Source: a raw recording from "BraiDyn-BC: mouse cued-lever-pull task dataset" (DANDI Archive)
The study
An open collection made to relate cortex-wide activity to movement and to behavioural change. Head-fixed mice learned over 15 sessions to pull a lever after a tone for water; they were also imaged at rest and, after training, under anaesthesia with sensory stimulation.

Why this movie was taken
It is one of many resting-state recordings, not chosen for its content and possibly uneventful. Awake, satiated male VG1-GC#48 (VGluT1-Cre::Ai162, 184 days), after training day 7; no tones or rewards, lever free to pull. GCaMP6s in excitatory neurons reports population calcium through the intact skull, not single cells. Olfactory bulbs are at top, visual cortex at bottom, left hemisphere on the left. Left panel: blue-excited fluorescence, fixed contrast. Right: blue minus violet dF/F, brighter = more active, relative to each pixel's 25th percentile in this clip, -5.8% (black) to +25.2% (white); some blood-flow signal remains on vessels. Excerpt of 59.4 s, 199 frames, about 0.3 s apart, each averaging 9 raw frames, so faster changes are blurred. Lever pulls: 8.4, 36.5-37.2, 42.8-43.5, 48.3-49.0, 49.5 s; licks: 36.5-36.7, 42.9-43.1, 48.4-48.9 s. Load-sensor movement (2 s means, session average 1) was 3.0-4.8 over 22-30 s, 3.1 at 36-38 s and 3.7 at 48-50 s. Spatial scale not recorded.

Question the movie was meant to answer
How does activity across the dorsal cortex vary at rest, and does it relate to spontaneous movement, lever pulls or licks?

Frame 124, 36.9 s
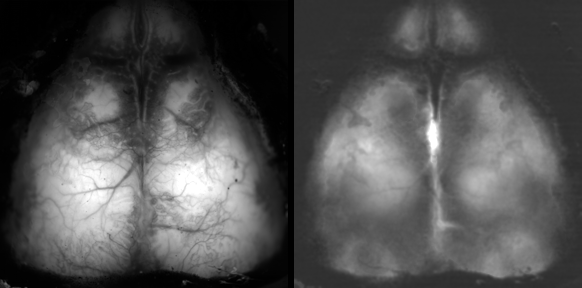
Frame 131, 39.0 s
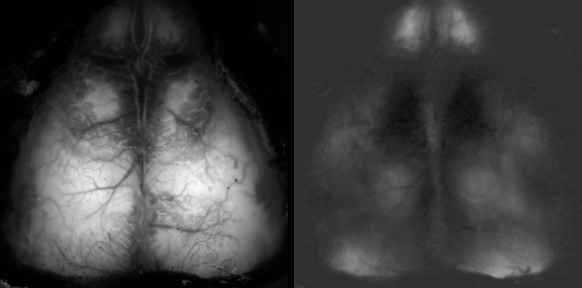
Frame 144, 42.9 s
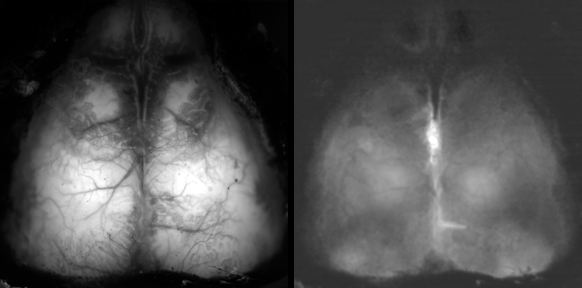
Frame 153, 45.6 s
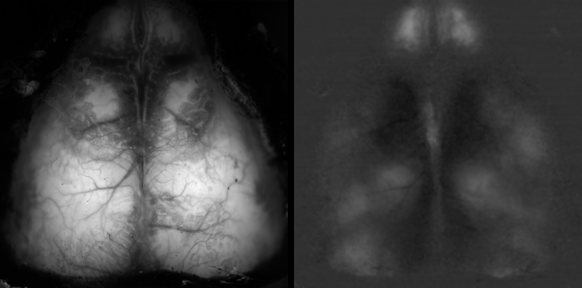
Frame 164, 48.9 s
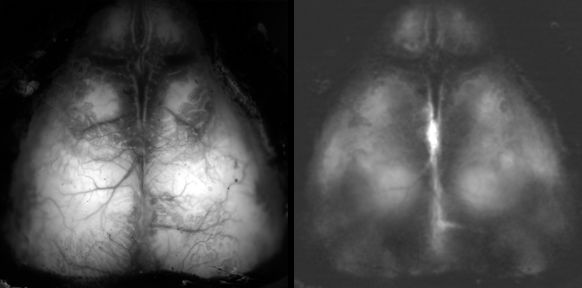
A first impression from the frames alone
Brief flash along the midline sinus with each of the three licking pulls. At 36.9, 42.9 and 48.9 s the sinus becomes the strongest signal in the field. It fades within a frame or two (weaker at 37.2 s, gone by 44.1 and 49.2 s) while neighbouring somatosensory-parietal cortex stays strong. The 8.4 s pull has no licks and no flash, and the notes report none with the brief second pull at 49.5 s. Neuronal GCaMP6s would not be expected to follow vessel outlines or to disappear while adjacent cortex stays active. The likely cause is a pressure or displacement event during licking or straining: venous emptying, or brain and dura shifting against the skull. If so, the dataset holds a mechanical marker of orofacial or abdominal effort, and also a contaminant of midline cortex signals.

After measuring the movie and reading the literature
Licking briefly brightens the brain's midline vein
In two head-fixed mice the big vein along the middle of the brain brightened for about a second in 26 of 30 licking bouts, most likely because it briefly held less light-absorbing blood, which simple blood correction can leave looking like nerve activity.

Tests that could not be run come first: full-rate blue and violet stacks, GFP-only mice, jaw video and axial position. Cause and mechanism are therefore untested. One test came out against a wider claim: regressing blue on violet, as the authors do in a similar way, removes most of the flash.

What is seen is solid. When mouse #48 licked in this clip, the superior sagittal sinus and a right tributary brightened in 3 of 3 events, reaching 16.3-18.2% above nearby cortex against 1.2% frame-to-frame noise. It is in raw blue fluorescence and is not in-plane motion.

Across four movies and two mice, with the same window for every event, 26 of 30 lick bouts exceed the lick-free 95th percentile; pulls without licks do so in 2 of 14. In mouse #48 the link is close: 21 of 22 bouts, including three licks without pulls. In mouse #51 it is weaker, 5 of 8, and one pull with no recorded lick (24.6 s) gives a full-sized flash. A lick-free pull in #48 (37.2 s) gives about half. Either the sensor missed tongue movements, or other effort can do it. Body load alone is not enough in the main movie (nine lick-free bins, at most 2.0% against 4.2-5.6%), but in #51 the ranges overlap. Two lick-free movies show no such flash, but come from other mice, so they are weak controls.

The reading is less absorbing blood, not calcium. On vein pixels chosen from other events, the violet reference rises 6.2-10.4% in all 16 tested flashes, while somatosensory cortex stays within 2.6% of zero. Blue rises about twice as much as violet, which is unexplained. Collapse, compression, faster drainage, or an axial shift of brain and dura remain open.

Could processing have made it? Not the flash itself, since raw blue has it. Its displayed size comes from 1:1 subtraction, which leaves 7.0-14.4%, against -3.4 to +4.5% after regression. Averaging nine raw frames blurs timing, so lag to individual licks is unknown. Violet was reconstructed from 8-bit panels. Clips are one-minute excerpts not chosen for licking.

The nearest paper opened, PMC11931294, shows a haemoglobin drop in sagittal draining and meningeal veins at locomotion onset; PMC4181491 shows dural constriction with running; PMC12119086 warns about the sinus and licking-driven motion. What is left as new is the lick link, in the sinus itself, in two mice. The searched parts of the data paper do not report it. Practical lesson: use regression, not 1:1 subtraction, near the midline in lick tasks.

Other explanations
1) Axial shift of brain or dura against the skull during licking: about 35% as a contributor (overlaps with the blood account). Not testable here. PMC12119086 names chewing and licking as strong drivers of brain movement.
2) General effort or body movement: about 15%. Against: main movie load 3.0-4.8 without licks gives at most 2.0%. For: #51 overlaps (lick bins 1.0-2.9%, lick-free bins 0-2.1% at load 1 or more), its 24.6 s pull, and load correlation in lick-free bins (r 0.64, n 18; other4 r 0.71, n 6).
3) Calcium below the sinus: about 10% as main cause. Against: venous outline, violet rise, ends while cortex stays high. For: blue excess.
4) In-plane motion: under 5%.
5) Processing or electrical artefact: under 5%. It is in raw blue and restricted to veins. The displayed size does depend on 1:1 subtraction.

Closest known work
PMC11931294 (opened by keyword), nearest: locomotion in awake mice gives an early, fast total-haemoglobin drop in large veins draining to the sagittal sinus and in meningeal veins. Same: rapid blood loss in midline veins with behaviour. Differs: running, barrel-cortex window, haemoglobin imaging. Left as new: the lick link, the sinus itself, and its leak into 1:1-corrected GCaMP.
PMC4181491 (opened): abstract; most dural vessels constrict during locomotion (-11.2%). Differs: running, over somatosensory cortex.
PMC12119086 (opened by keyword): GFP imaging shows behaviour-linked haemodynamic occlusion; suspects the sagittal sinus contributes more in ACC; names licking as a driver of brain movement. Differs: no lick-locked sinus flash in the passages read.
PMC7647397, PMC11177117, PMC10152182: title and opening only, not opened.

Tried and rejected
Rejected: in-plane motion; lever pull as sufficient trigger in #48. My earlier bout counts used longer windows for longer bouts; the equal-window test replaces them (27/30 became 26/30; #51 6/8 became 5/8). My first violet estimate ignored camera offset and dim-pixel damping; checks correct this.
Came out against a wider claim: per-ROI regression of blue on violet (slopes 1.9-2.4, similar to the authors' method) leaves only -3.4 to +4.5% of the flash, residual SD 2.3-2.7%, so 'survives correction' holds only for 1:1 subtraction, 7.0-14.4% left. That fit includes the flashes and reconstructed violet, so it may overcorrect. Small lateral veins changed only 0.1-0.2% in high-passed contrast against 1.2-1.5% at the midline. Anterior sinus in #99 wanders up to 5% around pulls or movement, and its lick-free maximum posterior excursion is 3.6%, so small flashes would be missed there.
Not runnable: full-rate violet and blue stacks, GFP mice, jaw video, axial position, more mice. Ten searches found no lick-locked sinus signal.

